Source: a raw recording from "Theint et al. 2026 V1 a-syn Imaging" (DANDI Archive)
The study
Lewy body dementias involve alpha-synuclein aggregates in cortical neurons and impaired visual perception. Thy1-jRGECO1a mice were injected in primary visual cortex (V1) with alpha-synuclein pre-formed fibrils, which seed aggregates, or a control solution, then imaged awake through a cranial window over the following months.

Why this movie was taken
It is one of many recordings made to compare spontaneous and visually evoked activity; it was not chosen for what it shows and may be uneventful. Treatment and time after injection are not stated. The mouse is awake and head-fixed; the field is upper-layer V1. jRGECO1a brightens in neurons and their processes when they fire; it does not report aggregates. Left: fluorescence. Right: dF/F against each pixel's 30th percentile in the clip, black 0% to white +115%, smoothed; faint flickering grain is photon noise. By protocol, gratings drifting in one of 8 directions were shown for 1 s with 3 s of gray between; onsets and directions are not in the file. Excerpt of 59.6 s, 150 frames, each averaging 4 raw frames (10 Hz), so 0.4 s apart. Pixels 1.1 µm. Rigidly aligned; depth motion and bleaching uncorrected.

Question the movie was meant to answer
Which cells in this field change in fluorescence while gratings are being shown, when, and how strongly?

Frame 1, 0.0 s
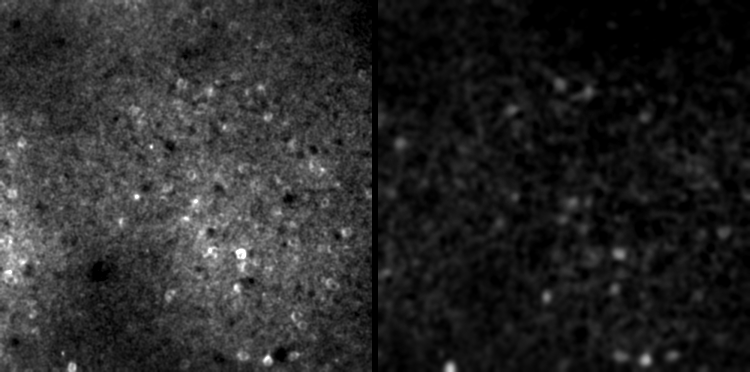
This is upper-layer V1 of an awake mouse, where Thy1-driven jRGECO1a labels mainly excitatory pyramidal neurons. When such a cell spikes, calcium enters through voltage-gated channels, binds the sensor and brightens it within tens to hundreds of milliseconds. The signal then falls quickly: in Thy1-jRGECO1a mice shown gratings under anaesthesia, somatic signals halved in about 0.11 to 0.18 s [PMC6181368]. One 0.4 s frame can therefore span a burst and most of its decay, and a cell that stays bright for several frames has probably kept firing. Many somata appear as rings because the sensor carries a nuclear export signal, and the haze between them is neuropil, the dense mix of dendrites and axons. Small dark discs are probably unlabelled cells or vessels in cross-section, and the broad dim patches probably lie under surface vessels.

Drifting gratings should drive neurons tuned to their direction, while running and arousal also modulate firing. With no stimulus times, timing alone must suggest which events are visual.

At this moment the network is mostly quiet, with sparse activity. A handful of scattered somata sit above their own baseline, most strongly a few at the lower border of the field, over only slightly raised neuropil. The brightest resting soma is only modestly raised, so its brightness mostly reflects sensor content or standing calcium. These cells may be decaying from spikes fired before the clip began.

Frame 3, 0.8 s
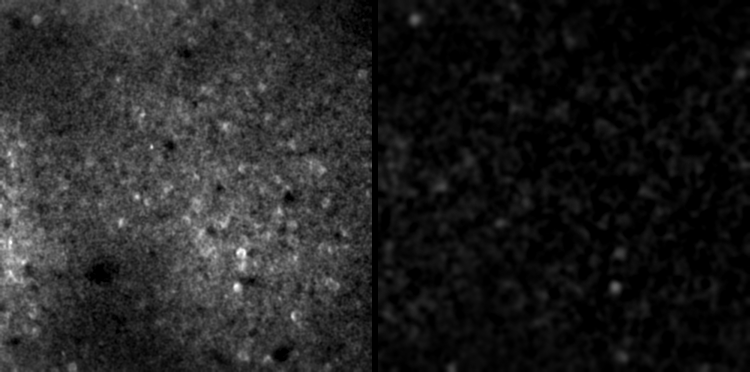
The active set shrinks over this interval, with no sign of a shared visual drive. The raised somata at the lower border lose most of their signal within 0.4 s, as expected once spiking stops, given how quickly this sensor dims. The brightest soma stays raised at 0.4 s, as a few cells up and to its left also stand out, then drops by 0.8 s, while its neighbour just below keeps its signal. That neighbour may still be firing, or may simply lie better in focus now.

A small shift in depth may add to the dimming: by 0.8 s many rings have softened and the dark discs, which carry little sensor, have lost a little contrast. The change is slight, so the fading is probably mostly calcium. The soma newly raised in the far upper corner could have moved into focus or just started firing. Neuropil stays near baseline, so nothing here suggests a grating response, though sparse tuned responses cannot be excluded.

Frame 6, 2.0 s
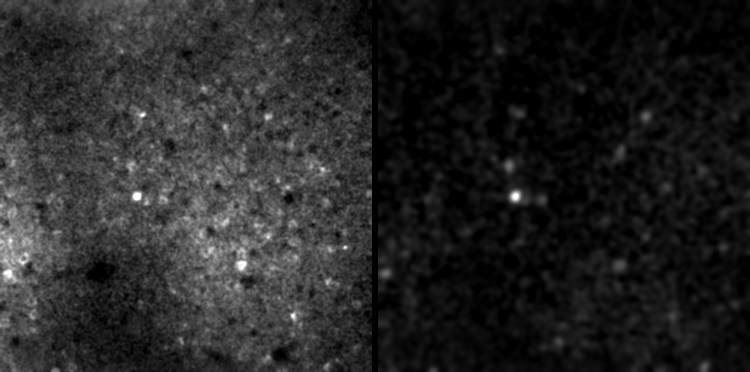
A small subset of neurons becomes active, and one fires long or hard enough to keep loading calcium. Left of centre, that soma is barely above baseline at 0.8 s, then climbs through 1.2 and 1.6 s to near the top of the dF/F scale at 2.0 s. The steady rise suggests continued spiking outpacing clearance, while a soma to its upper right peaks at 1.6 s and is already fading.

Neuropil brightens diffusely at 1.2 to 1.6 s, by about 6% of baseline, and is falling by 2.0 s. A brief shared input could do this, and its length would suit a 1 s grating recruiting a few tuned cells, but arousal could too. Focus explains less: the dark discs keep their contrast. Of the two stacked ringed somata below centre, the upper was brighter at 0.8 s and the lower from 1.2 s on, yet both rings stay visible, so the two cells probably fired in turn. The neighbour beneath them does fade in raw fluorescence by 1.6 s, so its earlier signal remains uncertain. The left-of-centre soma's size of rise and continued climb make firing the likely cause there.

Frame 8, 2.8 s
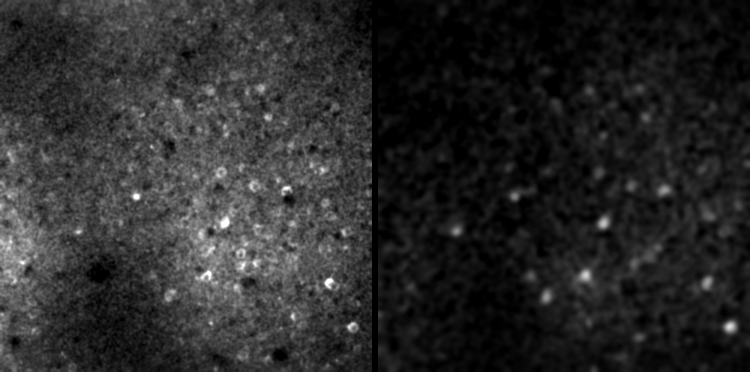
A different set of neurons appears active by 2.8 s. The soma beside a dark disc, right of centre, brightens first at 2.4 s and remains raised; it had also risen with the neuropil at 1.2 to 1.6 s. About half a dozen others, mostly in the lower right half, then rise within one 0.4 s frame. Several excitatory cells firing to shared input could do this, and one has a faint halo that may be its own processes or local neuropil.

A return in depth could have brought some of these rings into view, but the dark discs barely change, so firing is the better explanation for most. With onsets 4 s apart, this group and the neuropil rise at 1.2 to 1.6 s cannot both be grating-onset responses; one could be an offset response or spontaneous.

The left-of-centre soma falls from near the top of the scale to about a third of that by 2.4 s. This is an ordinary rate for jRGECO1a once a cell stops firing, so its earlier climb can still be read as sustained spiking.

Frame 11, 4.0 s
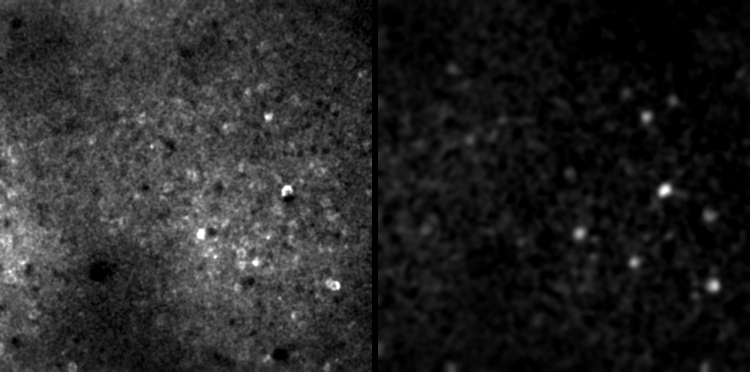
The active set turns over again, and one neuron stands out as firing afresh. The soma beside the dark disc is raised at 2.8 s, falls to near baseline by 3.2 to 3.6 s, then climbs to near the top of the dF/F scale at 4.0 s. A single 0.4 s step fits a burst loading calcium, and its ring stays faintly visible beside the disc in between, so it was not simply lost from focus.

Most of the 2.8 s group fades by 3.6 s, when neuropil also drops, as expected if the shared drive has ended. In the lower-right pair the left cell is bright first and its ringed neighbour then takes over; both outlines can be made out together, so these touching cells probably fired one after the other. The soma left of a small dark disc, near the centre, brightens from 3.2 to 4.0 s even while the field dims at 3.6 s, making firing there plausible.

With no neuropil surge shared across the field, these scattered rises look more like sparse spontaneous firing than a grating response, though a few tuned cells cannot be excluded.

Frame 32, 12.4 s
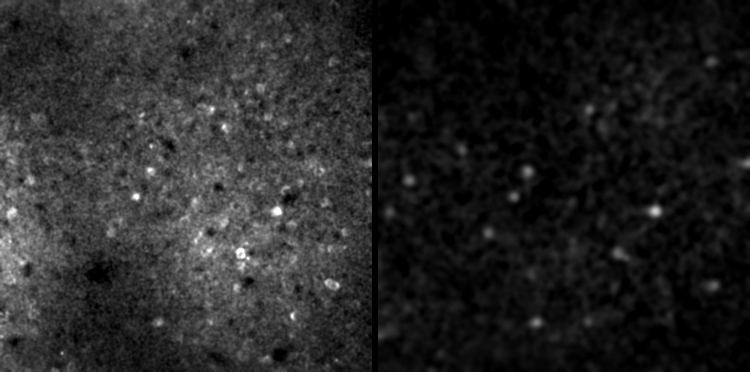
The network produces two broad surges 4 s apart, then returns to sparse firing. A lower-right soma first reaches the top of the dF/F scale alone at 4.8 s. At 5.2 to 5.6 s neuropil then brightens across the field by 13 to 15%, its strongest rise so far, with an upper-central soma, the lower-left pair and a few others, as expected if shared input recruits scattered cells and their processes. After near-silence at 6.8 to 7.2 s and quiet to 8.8 s, a second surge at 9.2 to 9.6 s raises a dozen or more widely spaced somata with slightly less neuropil. The upper-central soma and the lower-left pair take part again and reach the top of the scale, the former at 10.0 s. Most fade by 10.8 s. The ringed pair below centre stays recognisable through the second surge, so a focus shift alone is a weaker explanation.

The left-of-centre soma and its neighbour brighten again from 11.2 to 12.0 s, probably a local firing episode; a different soma below the dark disc then brightens.

These neuropil rises follow the one at 1.2 to 1.6 s at exact 4 s steps, the grating interval, so a visual response is now the leading explanation. Different cells joining each time would fit changing directions.

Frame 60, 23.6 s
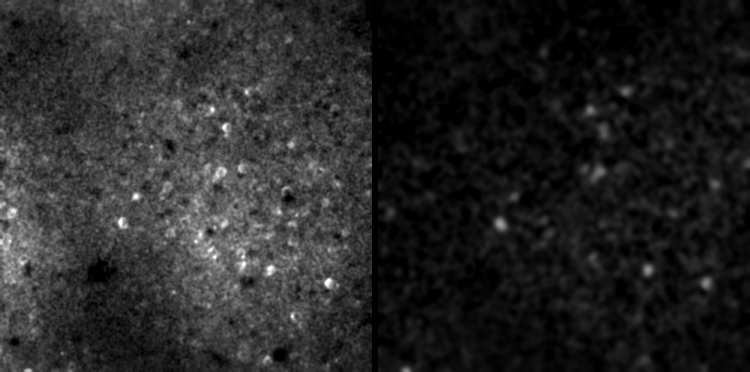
The network keeps brightening at the grating interval, weakly at 13.2 and 17.2 to 17.6 s and more strongly at 20.8 to 21.2 s, with near-silence at 14.4 to 15.2 and 18.4 to 18.8 s. A right-hand soma and one left of upper centre join the 13.2 s rise; few cells join that at 17.2 s. A weak neuropil rise with few bright somata would fit a direction that these cells do not prefer.

Before the third rise, one of three somata around the centre is bright from 20.0 s, and all three are near the top of the dF/F scale by 20.8 s. They lead the neuropil peak, so they may have fired spontaneously or to something other than the grating. All three fall to about a third of their peak by 21.2 s, a normal rate for this sensor when firing stops, and the rings of the two right-hand cells remain visible. As they fade, the upper-central soma and an upper-left one rise with the neuropil peak and decline over the next frames.

The peaks since 1.2 s have stayed on a 4 s rhythm through six cycles, which makes grating drive likely. Somata and neuropil then dim together to a low at 22.8 to 23.2 s. The scattered rises at 23.6 s lie off that rhythm, so spontaneous firing fits better.

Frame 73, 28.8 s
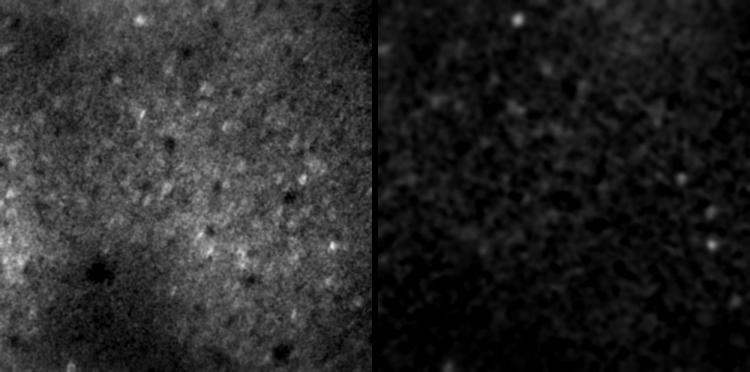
Two partly separate sets of neurons become active about 2 s apart, with near-silence between them. At 25.2 to 25.6 s about ten scattered somata are raised with neuropil, including the lower-left pair near the top of the dF/F scale and a ringed soma at the right that peaks at 26.0 s. The pair and the ringed soma stay recognisable but much dimmer at 26.4 s, so firing followed by calcium clearance is a good explanation.

At 27.2 to 27.6 s a mostly upper group brightens with a similar neuropil rise, then largely fades by 28.0 s. One upper-left member reaches the top of the scale at 27.6 s and is slower to fall, favouring its own continued firing. The fine pattern of dark discs also shifts between 26 and 28 s, so a change in depth probably helped reveal this group.

The 25.2 s surge comes exactly 4 s after that at 21.2 s and continues the series. The 27.2 s event lies about 2 s off it and could be an offset response, arousal, spontaneous firing or partly the depth change; one extra event does not break the rhythm.

By 28.8 s rings and discs blur widely, so motion probably hides cells, and the few raised somata are uncertain.

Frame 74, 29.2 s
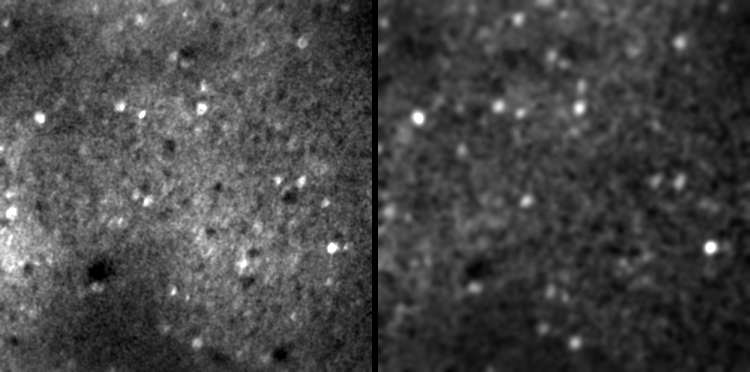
V1 enters another field-wide surge within a single 0.4 s step, 4 s after the one at 25.2 s. A dozen or more scattered somata rise together, a left-hand one and one at the right to the top of the dF/F scale, while neuropil brightens across most of the field by nearly a quarter, far more than in earlier surges. Shared input driving scattered pyramidal cells and the processes around them would produce this combination, and its timing continues the grating series.

Motion probably inflates it. Somata blurred or missing at 28.8 s are now sharp, including the left-hand one, so their jumps overstate calcium entry. The large dark disc, which should hold little sensor, also brightens in raw fluorescence by about a fifth, so out-of-focus light or a move toward brighter tissue adds to the rise. A second disc near the lower border hardly changes, which argues against stray light added evenly to the image.

The right-hand soma was already visible and raised at 28.8 s and had risen at 13.2 s, making firing more plausible there. Sixteen seconds is four grating cycles; eight evenly ordered directions would bring the opposite direction then, so orientation tuning is possible, but the order is unknown.

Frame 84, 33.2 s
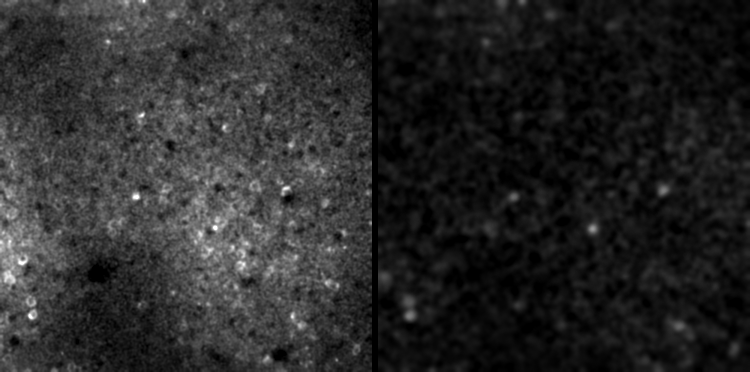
The field-wide surge collapses within 0.8 s, and V1 then shows a much sparser event that looks like firing in a few neurons. By 30.0 s neuropil is near baseline and a partly different central group is modestly raised, while many ringed somata come into view. The exceptional size of the 29.2 s surge therefore probably owed something to a different depth, on top of a response.

After near-silence at 30.4 s, two neighbours right of centre and one near the right border reach the top of the dF/F scale at 30.8 to 31.2 s, with little neuropil change. The lower-right neighbour holds the top of the scale until 32.0 s, fades by 32.4 s and persists as a dim ring at 33.2 s. Because jRGECO1a dims within a few tenths of a second, four bright frames mean more than a second of continued firing rather than slow clearance.

This sparse event comes about 2 s after the surge, out of step with the 4 s series, so these cells may be firing spontaneously, to the end of the grating or to behaviour. At 33.2 s, 4 s after the surge, neuropil is rising again with only weak somatic rises, as a direction that few of these cells prefer would produce.

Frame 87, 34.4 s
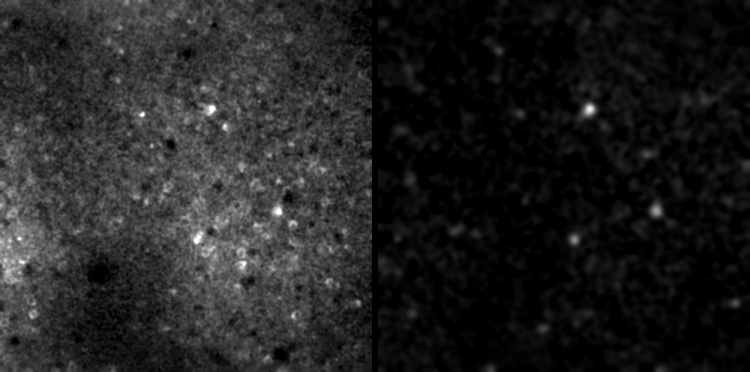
A small set of neurons fires as neuropil rises again, most clearly one in the lower-left pair. It is modestly raised at 33.2 s, reaches the top of the dF/F scale by 33.6 s and fades to near baseline by 34.4 s. Its ring stays visible and its partner does not brighten with it, so a burst followed by calcium clearance fits better than focus.

Left of centre, a cluster of four somata is modestly raised at 34.0 s, perhaps through shared local input, but they fade from raw fluorescence too by 34.4 s. Depth motion may contribute: the soma above the dark disc gives way to one below it, and the central soma to a neighbour. The bright upper-central soma at 34.4 s is a different cell from the one raised at 34.0 s and lies beside the soma that joined earlier surges. It was also raised at 24.4 s, off the grating rhythm, so it may be firing independently of the gratings.

Neuropil rises by about 9% at 33.6 to 34.0 s, 4.4 s after the 29.2 s peak and within one frame of the 4 s series, so this is probably a weaker grating response.

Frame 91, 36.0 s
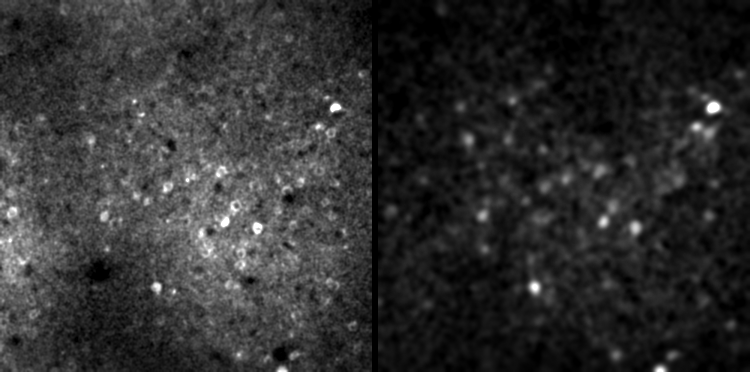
V1 moves from sparse firing in a few neurons to a broad surge by 36.0 s. The 34.4 s trio fades as a soma above centre jumps to the top of the dF/F scale at 34.8 s. It holds there at 35.2 s, then declines to a modestly raised ring by 36.0 s, which suggests a burst or prolonged firing followed by calcium clearance. An upper-right soma peaks at 35.2 s, dims but stays visible at 35.6 s, then brightens again, probably by renewed firing.

At 36.0 s it is joined by two close neighbours, a lower soma already faintly raised at 35.6 s, a central pair and many weaker cells, with diffuse neuropil brightening of about 11%. Shared input would do this, though a few rings come into view too, so depth motion may add.

This surge starts about 2.4 s after the neuropil rise at 33.6 s, and so falls between the beats of the 4 s series, like the 27.2 and 31.2 s events. The series itself has recurred since the start of the clip, so it remains the better marker of the gratings; these intervening events may be spontaneous, arousal-related or responses to the gray screen.

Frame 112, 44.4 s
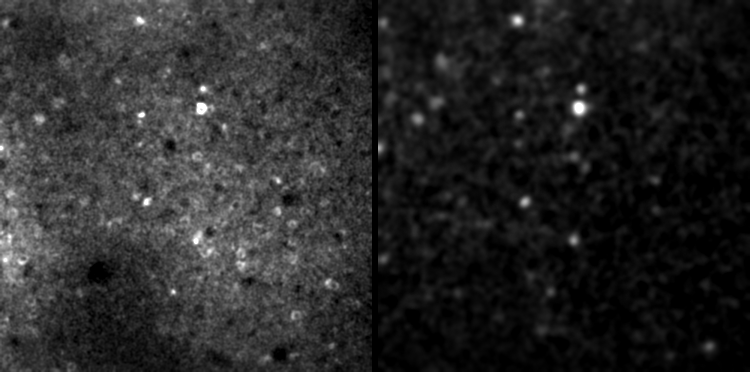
V1 stays broadly active until 37.6 s, falls silent, and then fires again on the grating beat. The 36.0 s surge persists as its members change, the upper-right soma holding the top of the dF/F scale to 36.8 s. At 37.2 s, on the 4 s series, the lower-left pair jumps to the top of the scale and the upper-central soma climbs by 38.0 s. Activity is gone by 38.8 s, apart from one lower-right soma that flashes at 38.4 s.

Scattered cells return from 40.0 s. At 41.2 to 41.6 s, again on the series, the upper-central and an upper-left soma reach the top of the scale with the lower-left pair. They weaken at 42.0 s and are nearly gone by 42.4 s, as neuropil also darkens, consistent with the end of a visually driven burst. The upper-central soma then returns to the top of the scale at 44.0 to 44.4 s, while the upper-left one rises only modestly and the lower-left pair stays dim. A left-of-centre soma joins by 44.4 s.

The upper-central soma remains a dim ring around a dark nucleus between its two episodes, so it fired twice rather than leaving and re-entering focus. Its second burst comes nearly 3 s after the first and over only modest neuropil, so it may be spontaneous.

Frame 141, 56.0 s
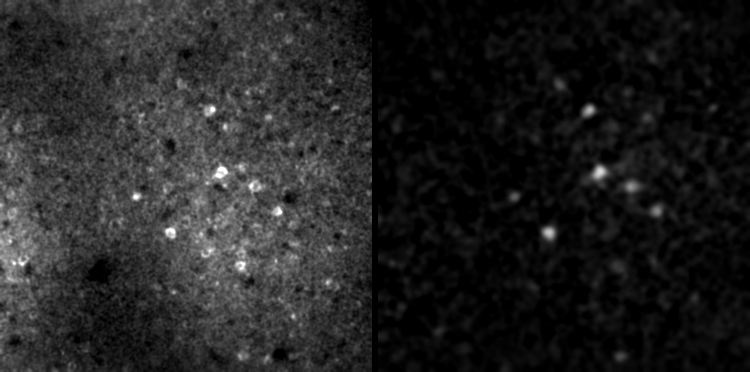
V1 responds at 45.2, 49.2 and 53.2 s, each on the 4 s grating series, with other sparse firing between. The first surge, to 46.0 s, is the largest: neuropil rises by up to 14% and more than a dozen somata join, including the right-hand soma near the top of the dF/F scale. That cell also rose at 13.2 and 29.2 s, so it recurs every 16 s, as orientation tuning would produce if directions follow a fixed order. At 49.2 s neuropil rises with few somata, and at 53.2 s the upper-central and upper-left somata rise moderately. Near-silence follows at 50.4 to 50.8 and 54.4 to 54.8 s, with rings still visible.

A second set fires between these beats. At 51.6 to 52.8 s a left-of-centre soma is near the top of the scale, with one beside the right-hand dark disc and a third right of centre; all fade by 53.6 s. By 56.0 s they return, the left one weakly, with central, upper-central and lower somata. These cells may prefer the gray interval or fire spontaneously.

The plane also shifts from about 44.4 s until 49 s, and one frame at 47.2 s is blurred. A soma just above the upper-central one stays visible over that period, so its long signal is probably partly focus.

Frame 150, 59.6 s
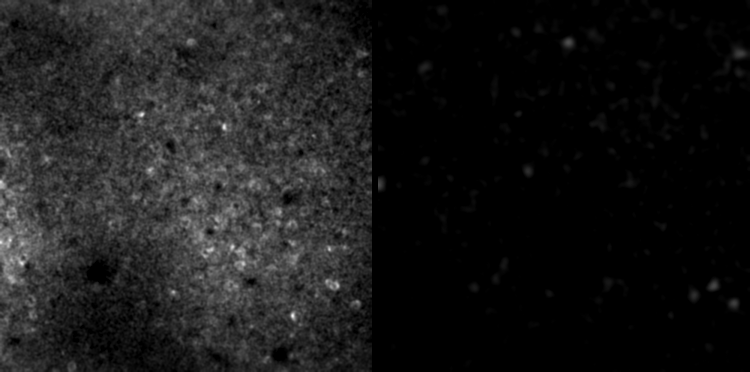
V1 passes from the sparse 56.0 s group into a broader surge with largely different members, then falls nearly silent. At 56.8 s the central soma has faded, while the one right of centre strengthens and a lower soma joins. By 57.2 s the lower-left pair reaches the top of the dF/F scale, with diffuse neuropil brightening of about 12%, as shared input would produce. The pair holds at 57.6 s while an upper-left soma strengthens. By 58.4 s one partner is faint and the other lost, which fits a burst then clearance, though softer rings toward the end suggest depth motion adds. The weak lower-right cells at 59.6 s are uncertain.

This surge completes the 4 s series that began at 1.2 to 1.6 s, so it is probably the response to another grating. The pair also rose at 9.2, 25.2 and 41.2 s, each four grating cycles apart, and at 5.2 and 37.2 s, eight cycles apart. Opposite directions share an orientation, so a fixed sequence of eight directions would bring a preferred orientation back at just such intervals; orientation tuning is therefore a good guess, although the direction order is not recorded.

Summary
In this patch of upper-layer V1, pyramidal neurons fire sparsely on top of a regular, shared rhythm. A cell spikes, calcium enters and brightens jRGECO1a, and the signal falls within a few tenths of a second once firing stops [PMC6181368], so rises lasting about a second reflect continued firing. Neuropil brightens every 4.0 s from 1.2 to 57.2 s: in 14 of 15 cycles the peak falls in the same 0.8 s window, and the average swing is about 14% from trough to peak. Scattered somata join each time, and near-silence often follows. The exception is the 36 to 37.6 s cycle, where an off-beat surge runs into the response. Such neuropil reliability is known for gratings in mouse V1 [PMC5519560]. Two other grating recordings of this study show a significant 4 s rhythm, while three made in front of a black screen do not.

Depth motion is real but modest: slow shifts near 8, 27 and 44 to 49 s, and plain blur at 28.8 and 47.2 s. The dark discs change only slightly within the cycle, so motion does not explain the rhythm, though it probably inflates the 29.2 s surge.

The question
The movie answers this well for timing and partly for individual cells. The 4 s series very probably marks the gratings, but without the log it cannot separate a response to grating onset from one to offset, or name a direction. The upper-central soma rises on about nine of the 15 beats, most strongly at 5.2, 9.2 to 10.0, 21.2, 29.2, 38.0 and 41.2 s, reaching the top of the scale (at least +115%) at 10.0 and 41.2 s. The lower-left pair rises at 5.2, 9.2, 25.2, 37.2, 41.2 and 57.2 s, often to the top of the scale; one member also does so alone at 33.6 s. The right-hand soma rises at 13.2, 29.2 and 45.6 s (+87 to at least +115%). Neuropil rises are weaker, mostly 6 to 15%. Other cells fire off the beat, including the strong 36.0 s group. The display saturates, so the largest values are lower limits, and a movement or arousal change locked to the stimulus could still contribute.

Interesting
1. The set of cells responding on a given beat resembles the sets four and eight beats away (16 and 32 s) more than chance, and is unlike those two and six beats away. The upper-central soma, the lower-left pair and the right-hand soma show it individually. Eight directions in a fixed order would do this, with opposite directions sharing an orientation and a quarter turn separating beats two apart. The pattern survives leaving out the 29.2 s surge and is absent between beats. The two other grating recordings do not show it, so confidence is moderate; the stimulus log would settle it.

2. Some cells fire mainly between beats. Two somata near and right of the centre lead the neuropil peak at 20.8, 36.8 and 56 to 56.8 s, and the upper-central soma fires again at 27.2 and 44.0 s, in the second case while remaining a visible ring beforehand. These could be offset responses, responses to gray, or spontaneous firing. Confidence in firing is good, in the cause low; compare trials with gray-only recordings while tracking running and pupil size.

3. A neighbour just above the upper-central soma stays raised from 44.4 to about 49 s, far outlasting most events. The plane shifted over the same period, and this cell also appeared during the shift near 27 to 29 s, so a lasting focus change probably contributes. Confidence is moderate; volumetric imaging with a calcium-insensitive marker would separate focus from firing.

